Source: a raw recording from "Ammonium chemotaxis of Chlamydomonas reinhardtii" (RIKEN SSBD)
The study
The authors put swimming green algae, washed into ammonium-free medium, in 100 mm Petri dishes between two 20 mm agarose blocks, one with 21 mM NH4Cl and one with none, so a gradient develops by diffusion over 24 h. They compare wild-type strains, motility, phototaxis and ammonium-transport mutants, and AGG1 transgenic lines.

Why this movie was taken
It is one of three similar photo series archived as the ammonium-transporter mutant amt4- (CC-4042). Four dishes (2 rows of 2) are seen from above, each with blocks at top and bottom. The dishes are unlabelled, so whether all hold that strain and treatment is unknown, and the ammonium block is not marked. Protocol: liquid about 2 mm deep, 10^6 cells/ml, even white light. Green is the algae's own pigment and reflects local cell density, through movement or growth; single cells are not resolved. Frames 1, 2, 3, 5 and 9 are photos at 0.0 (setup), 3.3, 6.3, 11.7 and 24.4 h; the others are black. About 240 µm/pixel (estimated). Dishes were cropped, rescaled and tiled; small shifts remain, and exposure, tint and glare vary.

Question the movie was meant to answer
Does the distribution of amt4- cells between the two blocks change over 24 h, and if so when and where?

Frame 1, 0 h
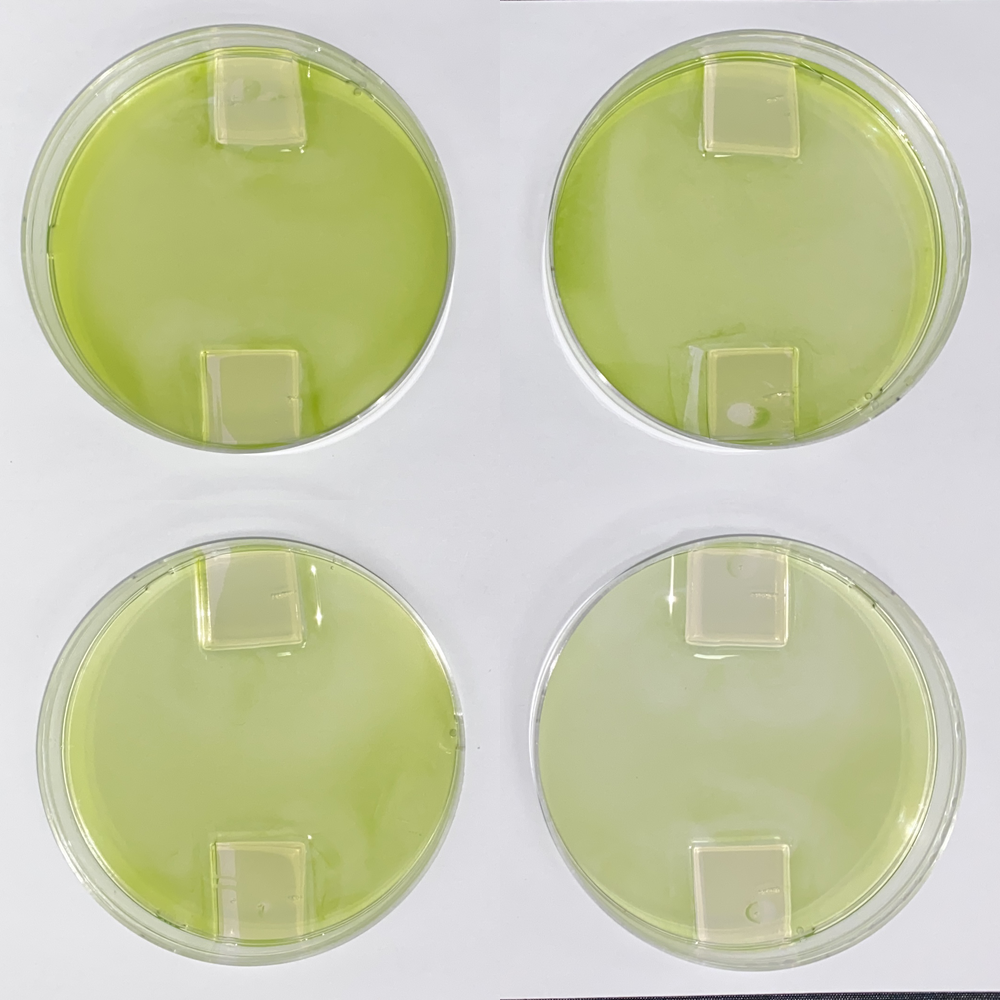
Each dish holds a population of *Chlamydomonas reinhardtii*, single-celled algae that swim with two beating cilia, typically at around 100 µm/s. They have been washed free of ammonium, a preferred nitrogen source. One agarose block should now begin releasing it while the other serves as the control. Small ions diffuse only a centimetre or two in a day, so the gradient should be steepest near the source and reach the dish centre, some 2–3 cm away, late, unless convection stirs the liquid. Cells normally import ammonium through AMT-family transporters. The experiment asks whether the amt4- mutant still redistributes along this gradient; other work reports that vegetative cells lacking AMT4 do so normally, which would mean sensing does not depend on this importer (PMC11621555).

At setup, the cells are suspended throughout all four dishes, with no front at any block. Chlorophyll makes their density visible: it is patchy, with denser zones along parts of the wall and paler clouds across the middle. Pouring, local swimming or liquid depth probably explains this, since a gradient has had no time to form. The upper-left dish looks densest and the lower-right palest; the paper around them is almost equally bright, so the cultures probably started at different cell or pigment densities. The blocks look pale because the agarose displaces the suspension. Both lower dishes already hold somewhat more cells in the half nearer their lower block, the baseline against which later gains on that side must be judged.

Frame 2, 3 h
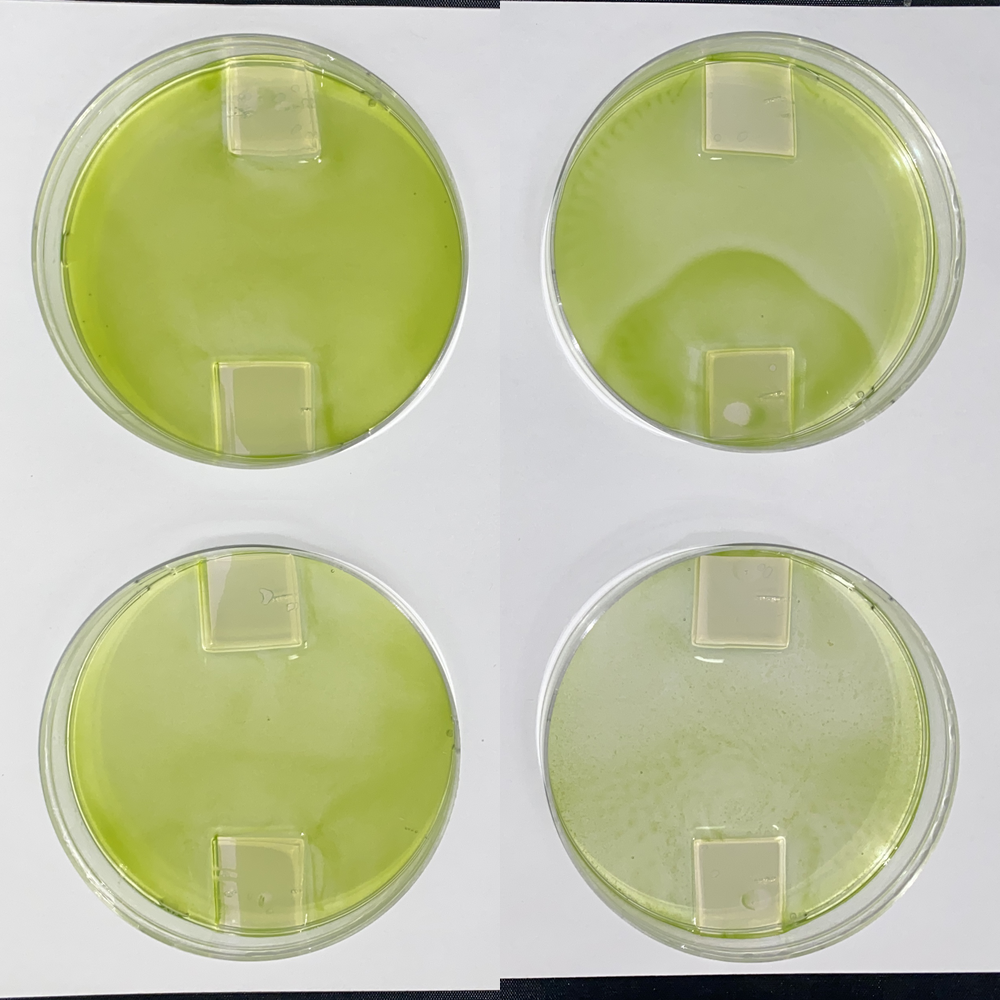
In one dish, the upper-right, swimming cells have gathered into a dense, dome-shaped zone around the lower block. The suspension outside has thinned only slightly, mainly mid-dish and in front of the opposite block, with a narrow pale rim just beyond the dome, so recruitment is still mostly local. A sharp-edged dome built within 3.3 h points to movement rather than growth. Directed swimming up a gradient from that block is the likely cause, though the ammonium source is unmarked. The cells are densest along the outer edge, roughly 2.4 cm from the block, and sparser between it and the block, so they may be gathering at a preferred or threshold concentration. Diffusion alone would deliver only trace ammonium that far by now, so either the cells respond to very low levels or convection has spread it. Near the wall toward the opposite block other cells have sorted into regularly spaced streaks, probably bioconvection.

The lower-right population has turned speckled, with a faint band around its lower block; clumping, settling or small bioconvection patterns could explain this, and its balance between the two halves has not changed since setup. Both left-hand populations remain diffuse, without clear accumulation at either block. If all four dishes hold amt4-, the response is not uniform, but their identities are unknown.

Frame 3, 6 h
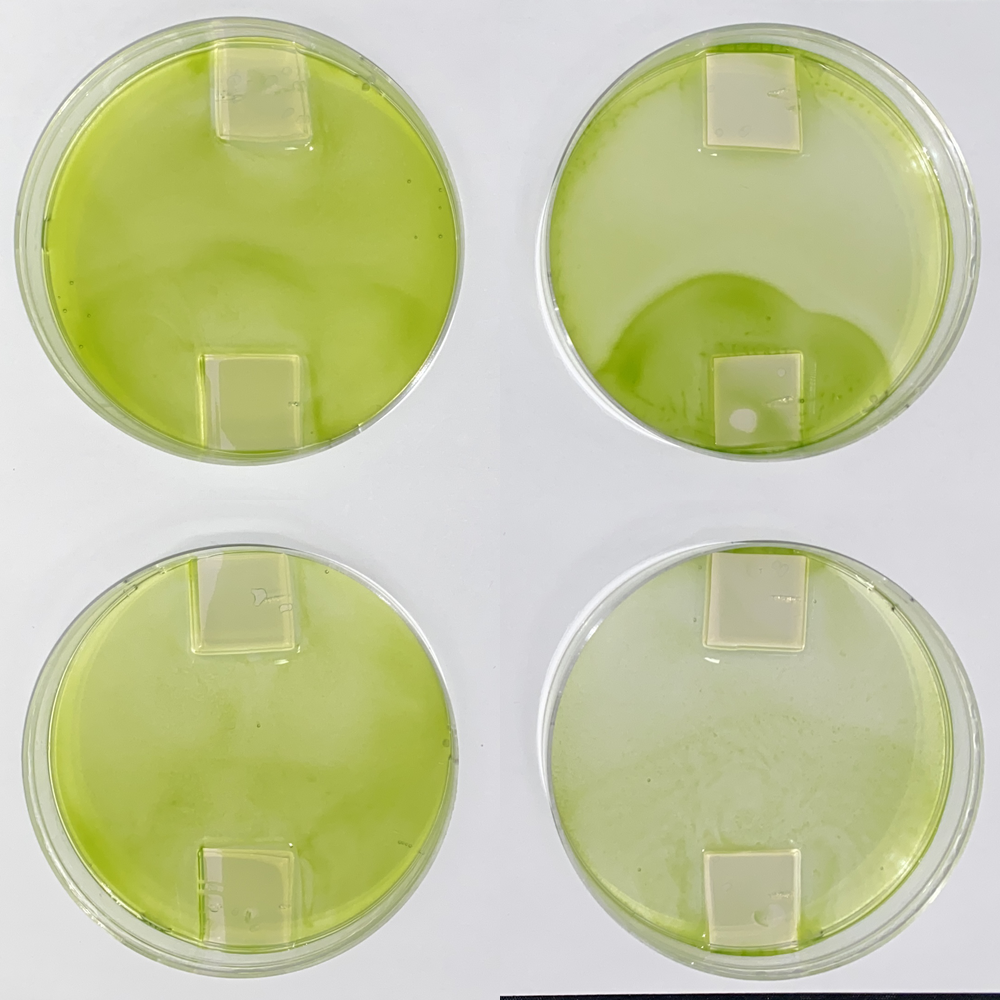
In the upper-right dish, the cells keep gathering around the lower block, and now the suspension outside the dome thins clearly, by about a third. This complementary gain and loss strengthens recruitment by swimming as the explanation. Their boundary has sharpened and drawn in a few millimetres, from about 24 to 19 mm from the block's face, although ammonium should be spreading outward. Cells may be climbing further up the gradient, or taking up ammonium fast enough to hold its edge back. The space near the block has filled in, with small clumps and streaks, which weakens my earlier idea that cells stop at a preferred concentration. Clumping or bioconvection could produce that texture. Some cells also line the wall behind the opposite block.

The upper-left population now forms a faint arc around its lower block, with a paler zone inside, resembling a weaker, later version of this response. The lower-left cells are becoming somewhat denser on the same side, behind a diffuse, nearly straight edge about 2 cm from the block; much of that bias was already present at setup, so the shift is modest. The lower-right stays sparse and mottled, with cells along the wall behind both blocks, so it does not clearly favour either.

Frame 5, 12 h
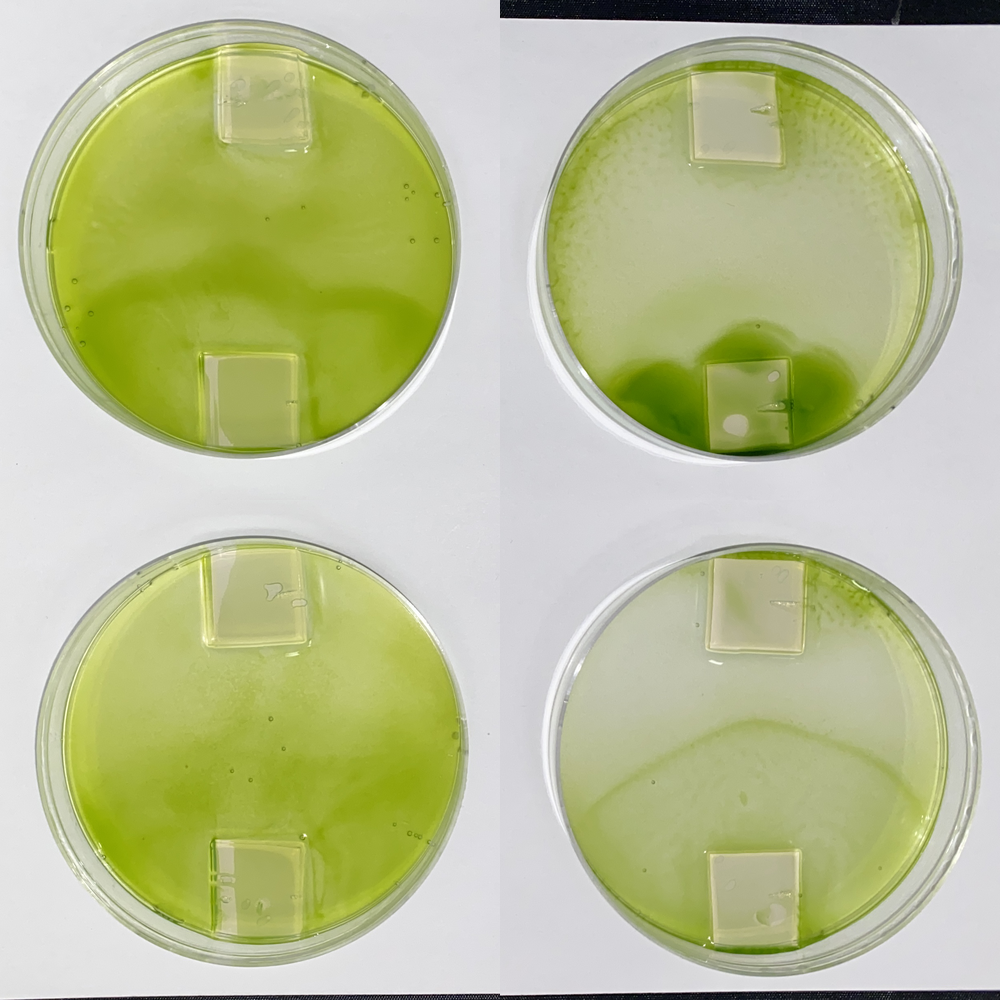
The cells in the upper-right dish have packed more tightly around the lower block: the dense front has drawn in from about 19 to 9 mm from its face, leaving a faint halo outside. Continued swimming up the gradient probably explains this, with uptake by the crowded cells perhaps shrinking the ammonium zone; growth could now add to the density. The population forms three lobes beside the block's exposed sides, perhaps reflecting release from each face or local convection. Other cells remain along the opposite wall in small clumps, possibly bioconvection plumes, so recruitment is incomplete.

The lower-right cells now form a thin, sharp arc about 3 cm from their lower block, with thinner suspension beyond it, so they have begun to favour that side, although some also cluster beside the opposite block. The upper-left arc has strengthened about 25 mm from its block without drawing in. The lower-left population has become plainly denser on the same side, to about 2.5 times the opposite half against 1.4 at setup, behind a diffuse edge near mid-dish rather than a sharp front. In both left-hand dishes the far half has not thinned since setup, so growth or pigment gain near the block probably adds to movement. All four dishes thus respond towards the same side, differing in timing and form; unknown identities prevent attributing this to AMT4.

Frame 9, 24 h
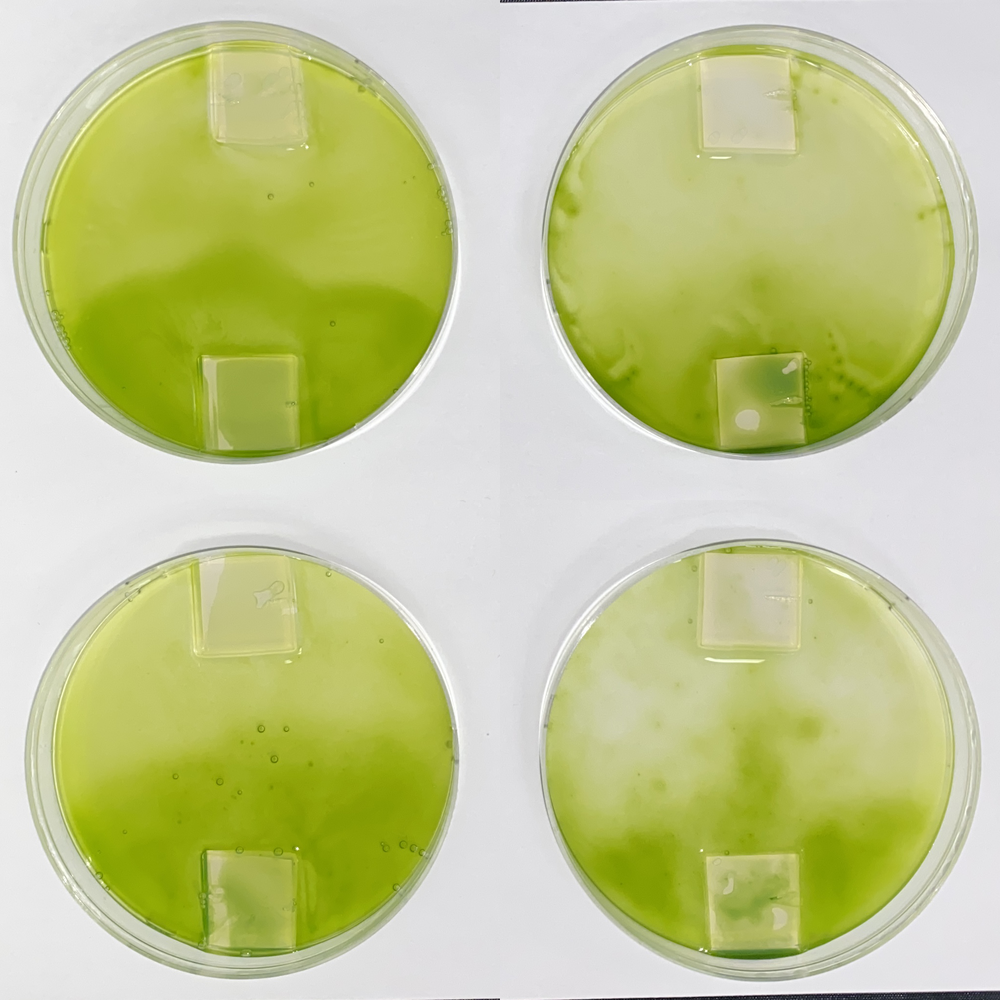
The upper-right population has loosened its gathering: the three dense lobes have dissolved, and cells now grade away from the lower block toward mid-dish, with small clumps and streaks nearby. Fewer line the opposite wall. The gradient may have flattened through diffusion, convection and uptake, or nitrogen-fed cells may respond less. Cells left without nitrogen in light could instead be turning into gametes, which lose chemotaxis to ammonium (PMC11621555, PMC4844308). Handling could also have mixed them, but the matching dish of a companion series loosens at the same stage, which makes an accident less likely.

The lower-right cells have abandoned their thin arc and their cluster beside the opposite block, and massed on both sides of the lower block, with patches reaching mid-dish, so recruitment there came later and more raggedly. That dish's total pigment has also risen strongly since 12 h, so growth or greening probably contributes. Patches within three of the lower block outlines suggest cells over or beneath the agarose.

The upper-left front has neither moved, at about 25 mm from its block, nor become denser; instead cells have filled the paler zone behind it. The lower-left population has continued to build up on its side. Its broad, nearly straight boundary is unlikely to be photographic shading, since the paper beside it is evenly bright, though light could still have guided the cells. All four favour the same side, but without identities or a wild-type comparison, AMT4's role remains unresolved here.

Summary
*Chlamydomonas* cells swim with two cilia and normally import ammonium through AMT-family transporters. Here, nitrogen-deprived populations were offered ammonium diffusing from one agarose block. At 0 h the cells were spread unevenly, without a front at either block, though both lower dishes were already somewhat denser in their lower half. By 3.3 h the upper-right population had formed a dense dome around its lower block, best explained by directed swimming. By 6.3 h its front had drawn inward and the rest of the dish had clearly thinned; by 11.7 h it formed tight lobes beside the block. By 24.4 h it had loosened into a broad gradient, perhaps because the ammonium gradient had flattened, the cells had become nitrogen-replete, or unfed cells had turned into gametes, which lose ammonium chemotaxis (PMC11621555, PMC4844308).

The upper-left population formed a faint arc at 6.3 h that strengthened by 11.7 h and then stayed put while cells filled in behind it. The lower-left population became gradually denser on the same side, modestly at 6.3 h and plainly by 11.7 h, behind a diffuse edge. The lower-right population had a faint band by 3.3 h, a sharp arc at 11.7 h and dense masses beside the block at 24.4 h. Movement dominated early in the upper-right dish. In the left-hand dishes, and later in the lower-right, pigment rose without matching loss elsewhere, so growth or greening probably contributed.

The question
Largely answered for distribution, not for AMT4. The distribution does change, and in all four dishes the cells end up denser toward the lower block. The response is clear in the upper-right dish from 3.3 h, emerges in the upper-left at 6.3 h, builds in the lower-left from about 6.3 h and is plain there by 11.7 h, and is distinct in the lower-right at 11.7 h. In the two companion series all eight dishes also end denser on that side, so the bias is reproducible and the lower block probably holds the ammonium. If these are all amt4-, the mutant still accumulates and AMT4 would not be strictly required, in line with a report that vegetative cells lacking it perform ammonium chemotaxis normally (PMC11621555). However, dish identities and the ammonium side are unmarked, and there is no wild-type comparison, so a reduced or delayed response cannot be assessed. The long interval between 11.7 and 24.4 h also hides late timing.

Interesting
1. The upper-right front retreats toward the block, from about 24 to 19 to 9 mm between 3.3 and 11.7 h, while ammonium should spread outward. The upper-left front stays near 25 mm. The crowd may consume ammonium and sharpen its own gradient, or may simply climb it. The retreat is clear, the cause uncertain. Ammonium could be sampled across the front at several cell densities, with and without an uptake inhibitor.

2. Wall-side cells form regularly spaced streaks and clumps in the upper-right dish (3.3–11.7 h), and the lower-right suspension becomes mottled. Bioconvection is plausible, and could stir ammonium faster than diffusion; clumping is an alternative. Confidence is moderate. Side-view imaging, tracer beads and shallower liquid would distinguish these.

3. At 24.4 h, dark patches lie within the lower block outlines of three dishes. Fainter patches lay within the upper-right dish's lower block and the lower-right dish's upper block at 11.7 h. Cells may enter thin liquid films under or over the agarose, possibly following ammonium there. Their presence is likely, their depth unknown. Confocal chlorophyll imaging with ammonium-free control blocks would test this.

